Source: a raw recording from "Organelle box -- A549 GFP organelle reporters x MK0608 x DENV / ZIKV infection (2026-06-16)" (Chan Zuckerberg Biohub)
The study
Live human A549 lung adenocarcinoma cells carrying one GFP organelle marker and one mCherry virus reporter are filmed with or without dengue or Zika virus, in the antiviral MK-0608 (blocks viral genome replication) or its solvent DMSO.

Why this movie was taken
It is one of 16 fields of well D3 (dengue virus plus 30 µM MK-0608), part of a comparison with infected DMSO and uninfected wells. It was not chosen for its content; fields may overlap and are not independent replicates. Top left: GFP-G3BP1, a stress granule marker (maximum projection, perhaps not the cells' full depth). Top right: label-free phase, one plane. Bottom left: mCherry pAL40, a dengue sensor; from general knowledge, such sensors are anchored in the endoplasmic reticulum and move to the nucleus once cut by the viral protease. Bottom right: merge, GFP green, mCherry magenta. Four frames, 0, 6, 12 and 18 h after the first; filming began a few hours after virus was added, dose not given. 0.353 µm per pixel. Spinning-disk confocal, fixed contrast, gamma 0.7, bright parts may saturate; no bleaching, drift or focus correction. Cells can move, divide or detach unseen between frames.

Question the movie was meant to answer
With MK-0608 present after dengue virus addition, do the distributions of the sensor and of G3BP1, and the state of the cells, change over 18 h, and in which cells?

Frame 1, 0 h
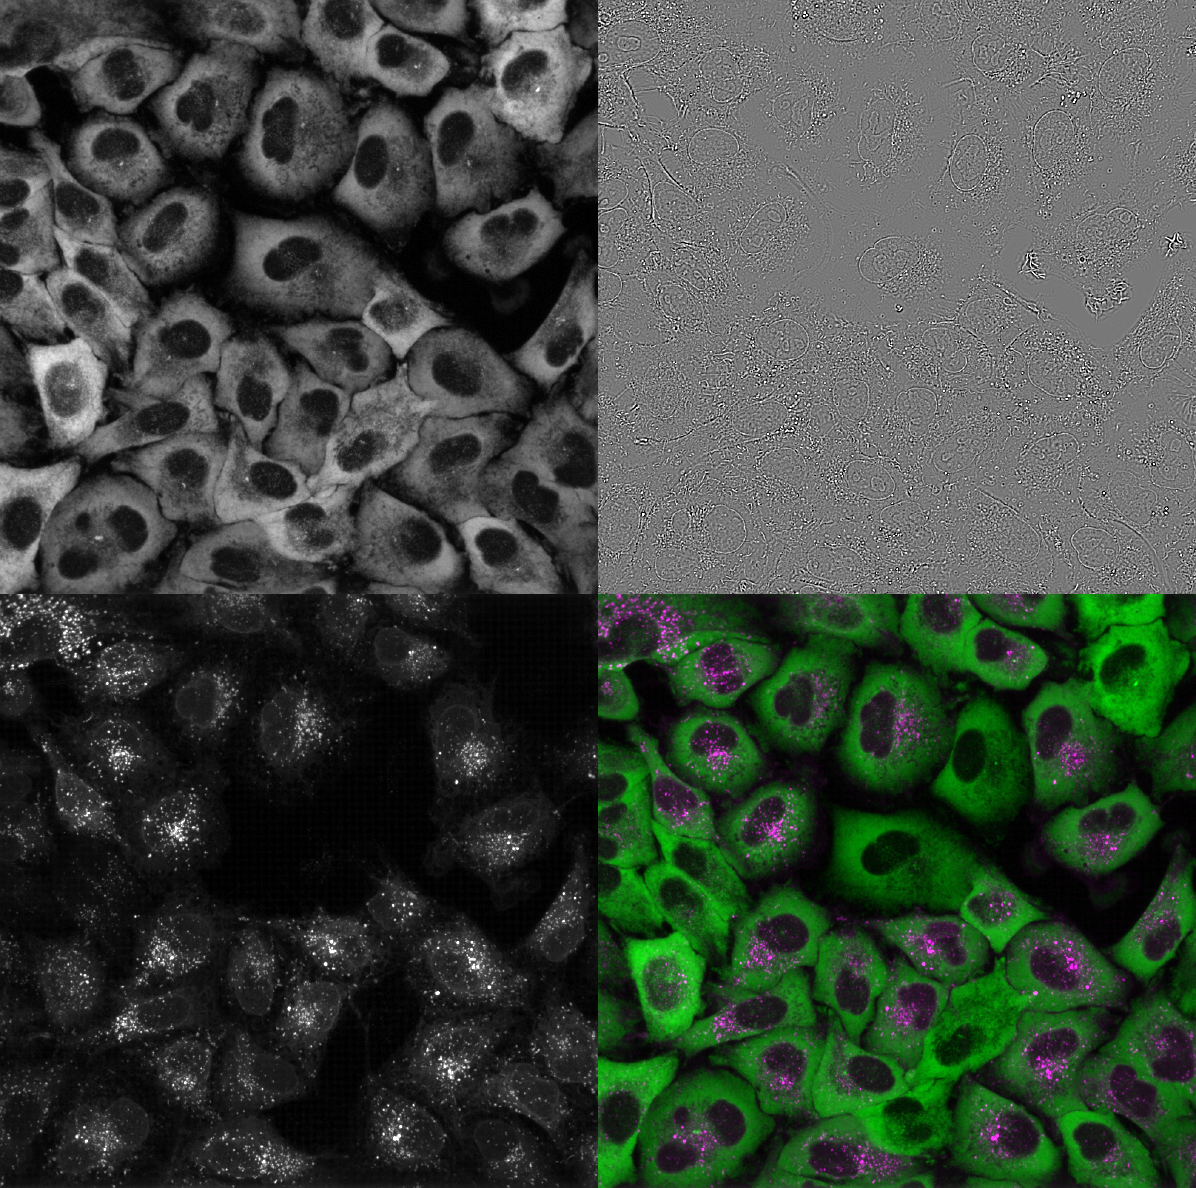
These A549 cells form a nearly confluent epithelial sheet in which two reporters follow different steps of dengue infection. G3BP1 binds RNA and normally stays dispersed in the cytosol; when translation stalls and untranslated mRNA accumulates, it condenses into stress granules, a response dengue is known to block in other work (PMC6613768). The sensor reports viral protease, which should release mCherry from the ER to enter the nucleus, as in a similar published reporter (PMC9640912). MK-0608, a nucleoside analogue, should stop the viral polymerase from amplifying genomes, so protease would come only from translation of incoming RNA, perhaps too little to register.

At this point the cells show neither response. G3BP1 fills the cytoplasm and is largely excluded from nuclei; the few small specks beside some nuclei also occur in uninfected cells and do not amount to a stress granule response. In sensor-expressing cells the nucleus is outlined by a perinuclear rim but is about as faint as the surrounding cytoplasm, while many bright puncta cluster beside it. These puncta are probably mCherry accumulating in lysosomes, where it keeps fluorescing (PMC3931630). Several cells, including the large one near the central gap, have little detectable sensor, so their infection cannot be judged this way. Cells are spread and mostly intact, including one with multiple nuclei. Infected cells given solvent have unfilled nuclei at this time too, so the dim nuclei here say nothing yet about the drug; infection is probably still too recent to detect.

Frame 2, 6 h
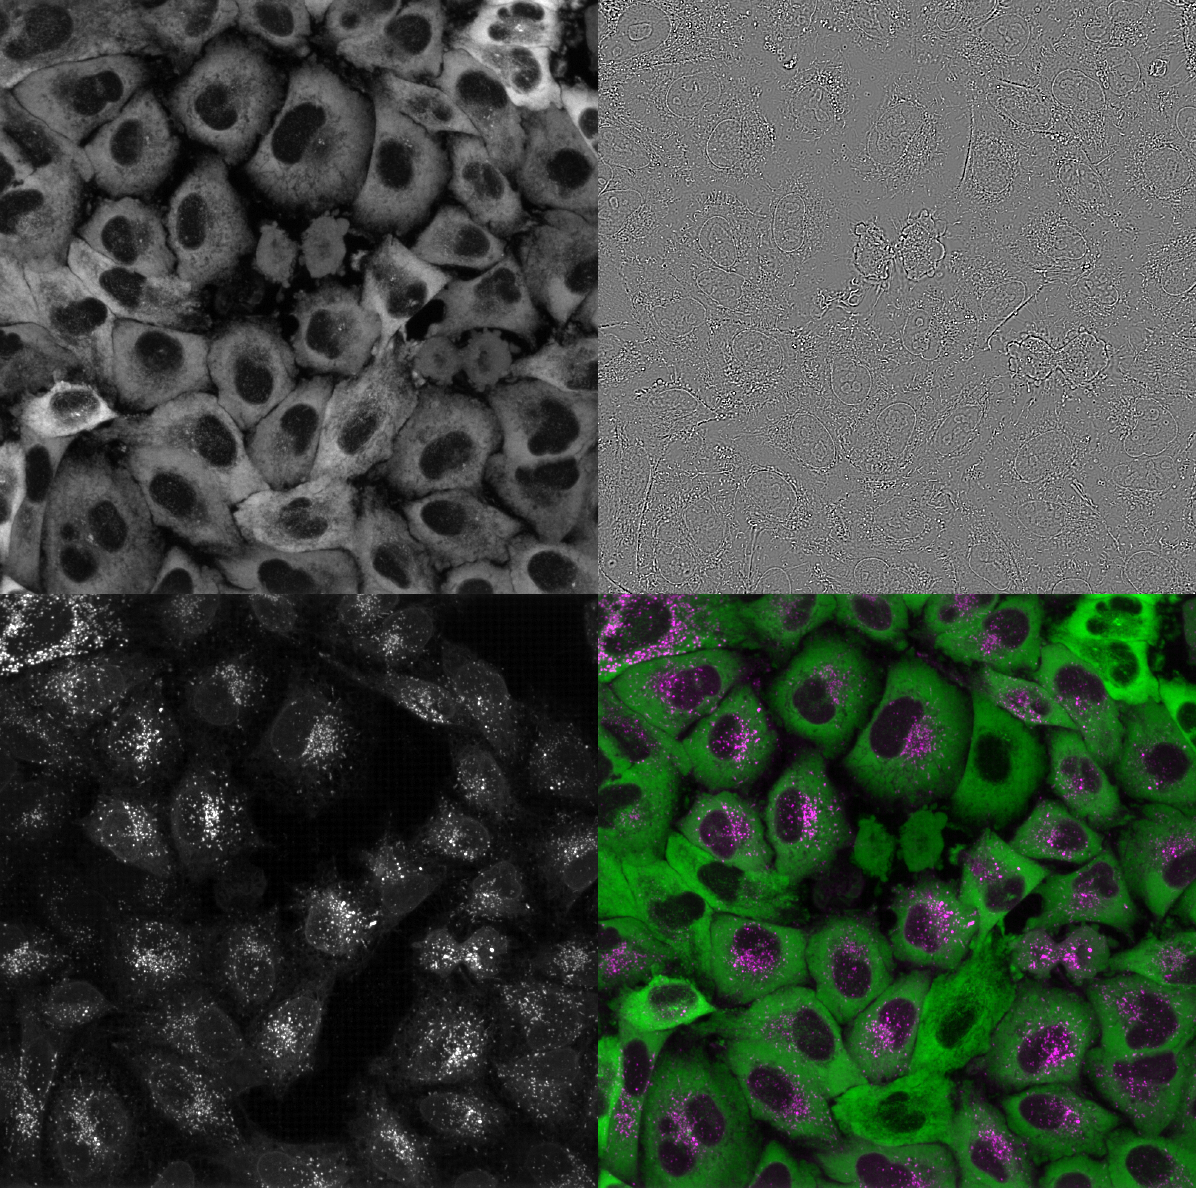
The sheet is still proliferating, and neither reporter shows a response to infection. Two cells are caught in late division as paired, rounded daughters joined across a narrow waist. Their edges bleb, but the symmetric pairing favors cytokinesis over apoptosis. The sensor-poor pair in the center probably descends from the large cell that lay there at 0 h. In both pairs G3BP1 lacks the usual dark nuclear void, as expected when the nuclear envelope has broken down and not yet fully restored exclusion, so this is not relocalization due to stress. In the other pair both daughters inherit sensor puncta, which fits the proposed lysosomal identity.

Elsewhere, sensor-positive interphase nuclei remain no brighter than their surroundings, with puncta beside them, and G3BP1 stays diffuse without new granules. Cells have shifted and largely filled the gap on the right. Infected cells given solvent already have a minority of sensor-filled nuclei at this time, whereas none of the nuclei that could be scored in this field is filled. That suits slower protease build-up when genome replication is suppressed, although the difference is still small and another field of this well has a filled nucleus.

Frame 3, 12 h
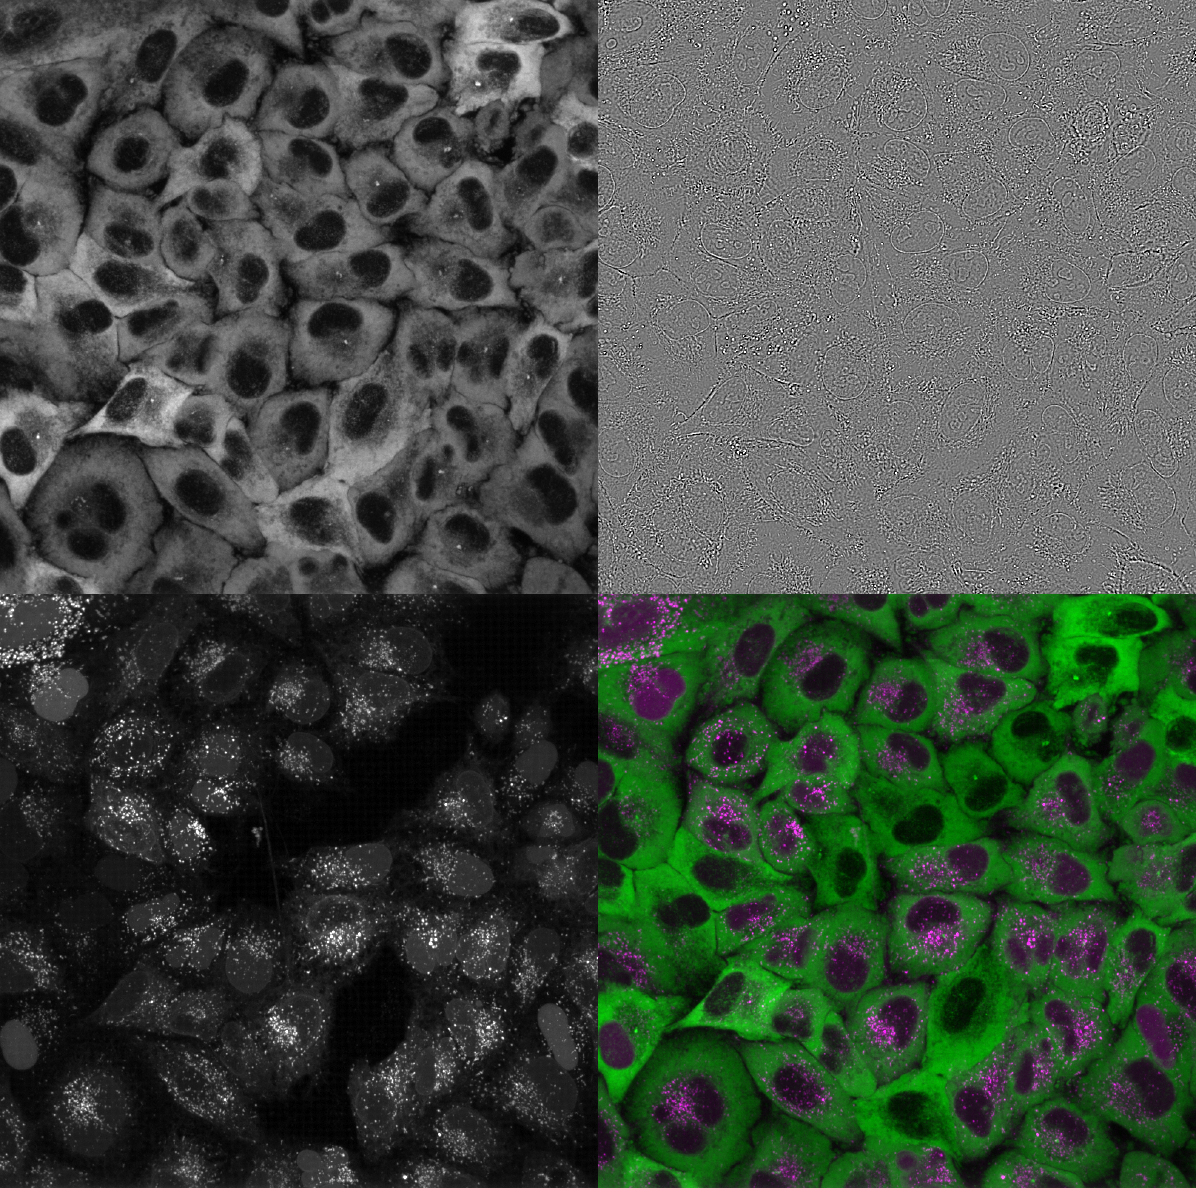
The dengue sensor is now being released into nuclei in a subset of cells, the first sign here of viral protease activity despite MK-0608. mCherry fills the nucleus most clearly in a cell near the upper left and in cells at the left and right edges, with weaker filling in several others; about a fifth of the scorable sensor-positive nuclei clearly exceed their cytoplasm. Uninfected cells, with or without the drug, show no comparable filling at this time, so background cleavage does not explain it. Infected cells given solvent have by now filled nearly all their nuclei, so MK-0608 has probably slowed the build-up of protease without preventing it. Incoming-genome translation or incomplete polymerase inhibition could supply the protease that remains.

G3BP1 stays diffuse and excluded from nuclei, even in the cells whose nuclei are brightest with sensor, so cleavage is not accompanied by stress granules. Many cells carry one or two compact juxtanuclear G3BP1 specks, probably small aggregates; they were present at 0 h and also occur in uninfected cells, so they are not a response to virus.

The sheet is denser, with smaller cells filling the central gap, consistent with completed divisions and migration. Two small ruffled cells side by side at the upper right are probably daughters finishing division rather than dying: each has a small G3BP1 void, as if exclusion were returning to a re-forming nucleus, and sensor is still spread through the cell.

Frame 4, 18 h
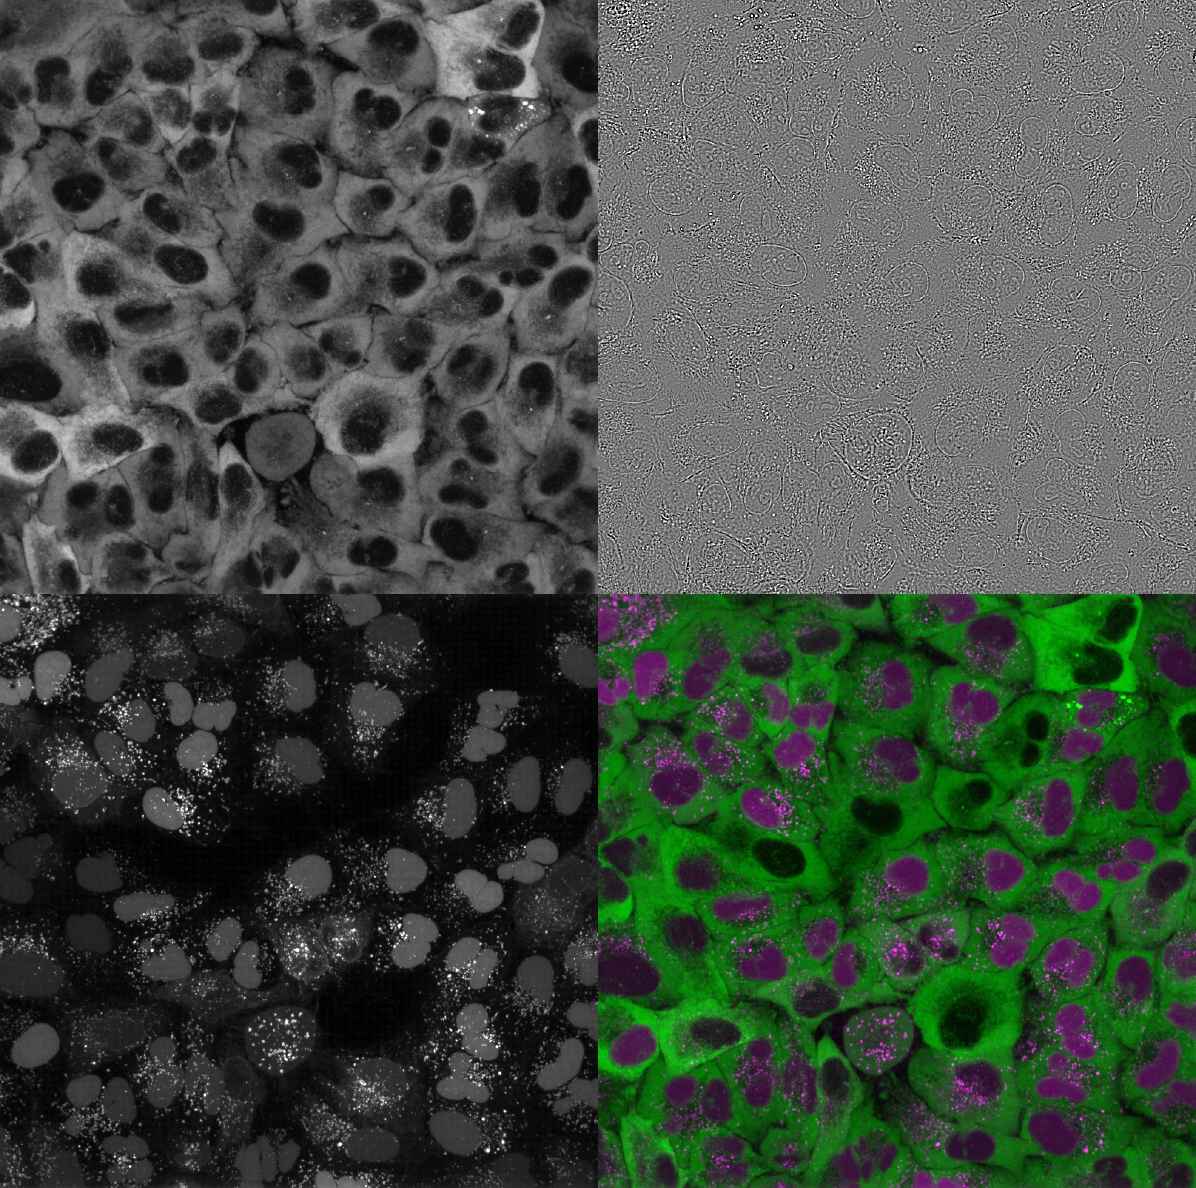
Viral protease activity, as the sensor reports it, has spread from a subset to most sensor-expressing cells despite MK-0608: mCherry now fills about four fifths of their scorable nuclei, leaving little in the cytoplasm apart from the persistent puncta. Uninfected nuclei remain essentially unfilled even now, so the cleavage is attributable to infection. The extent resembles what infected cells given solvent reached by 12 h, so the drug is associated with a delay of roughly one 6 h interval rather than a block, from one well per condition. Incomplete polymerase inhibition is plausible. Released mCherry can accumulate, so this records cumulative cleavage, not current protease level or genome replication. A few cells keep an ER-like pattern with unfilled nuclei, some filled nuclei stay dim, and sensor-poor cells remain uninformative.

G3BP1 stays diffuse in nearly all cells, with one exception: a cell at the upper right, beneath a bright sensor-poor cell, has many bright G3BP1 granules around its sensor-filled, lobed nucleus. These may be stress granules, though aggregates are possible. Several cells in each solvent-treated infected field carry such granules by now, so this cell may be an early case of a late-infection change; one uninfected cell elsewhere had granules too, so they are not specific to virus. It lies where the ruffled pair sat at 12 h and could be one of those daughters.

The sheet remains crowded without widespread death. One rounded cell below the center has lost its G3BP1 nuclear void and scattered its sensor puncta, so it is probably in mitosis.

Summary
This A549 sheet kept growing while the dengue sensor, after a delay, moved into nuclei in the presence of MK-0608. The sensor presumably starts tethered to the ER, and viral protease frees its mCherry to enter the nucleus. G3BP1 separately reports whether stalled mRNA condenses into stress granules. At 0 h sensor-positive nuclei were no brighter than their cytoplasm, with bright juxtanuclear puncta, probably lysosomal, that persisted throughout. At 6 h interphase nuclei were still unfilled, and two blebbing daughter pairs were finishing division. At 12 h mCherry clearly filled about a fifth of scorable sensor-positive nuclei, and by 18 h about four fifths, leaving little diffuse sensor in the cytoplasm of those cells. Uninfected cells did not do this, and infected cells in solvent did it sooner, in nearly all nuclei by 12 h. G3BP1 stayed diffuse and excluded from interphase nuclei, apart from sparse specks and one granule-rich cell at 18 h. Cells became smaller and more crowded, filling the gaps, without widespread death. Nuclear mCherry accumulates, so it records past cleavage rather than current replication, and incoming RNA could supply some protease.

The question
Sensor distribution clearly changes: interphase nuclei are unfilled at 0 and 6 h, a subset fill at 12 h, and most sensor-expressing cells are filled at 18 h, some dimly. Sensor-poor cells, including bright G3BP1 cells at the upper right and below the center, cannot be scored. G3BP1 distribution does not change generally; one upper-right cell forms granules at 18 h, and dividing cells lose the nuclear void at 6 and 18 h. The sheet stays viable and crowds. Against the control fields, nonviral cleavage is negligible, and MK-0608 goes with a delay of roughly one 6 h interval in sensor release and with fewer granule-bearing cells, not with protection from infection. One well per condition, unknown dose and 6 h spacing limit that comparison, and the sensor cannot say how far genome replication itself was reduced.

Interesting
1. One cell with a sensor-filled nucleus carries many G3BP1 granules at 18 h while similar neighbors do not. In solvent-treated infected fields several cells do so at 12 to 18 h, so granules may mark a later stage that the drug postpones; a lone uninfected cell with granules shows that ordinary stress is also possible. The granules are clear; their identity is uncertain. Staining for eIF3 and poly(A) RNA, cycloheximide treatment, and filming drug-treated cells for longer would test this.

2. Many cells have lobed or apparently multiple nuclei, present at 0 h and seemingly more common at 18 h. Uninfected cells with and without drug have them too, so neither virus nor drug is needed; faulty division, normal A549 variation and overlapping cells remain possible. Confidence in an increase is low. Counting DNA-stained nuclei with a membrane marker, with and without drug and virus, would test it.

3. At 18 h the probable mitotic cell, and two small adjacent cells above it that may be recently divided, lack strongly filled nuclei. Division may release nuclear mCherry and temporarily hide earlier cleavage, but the diffuse sensor in the mitotic cell is no brighter than in the sensor-positive pair dividing at 6 h, before any filling, so never having cleaved the sensor is equally possible. Confidence is low. Tracking every few minutes with a histone marker, then staining for viral antigen, would decide.

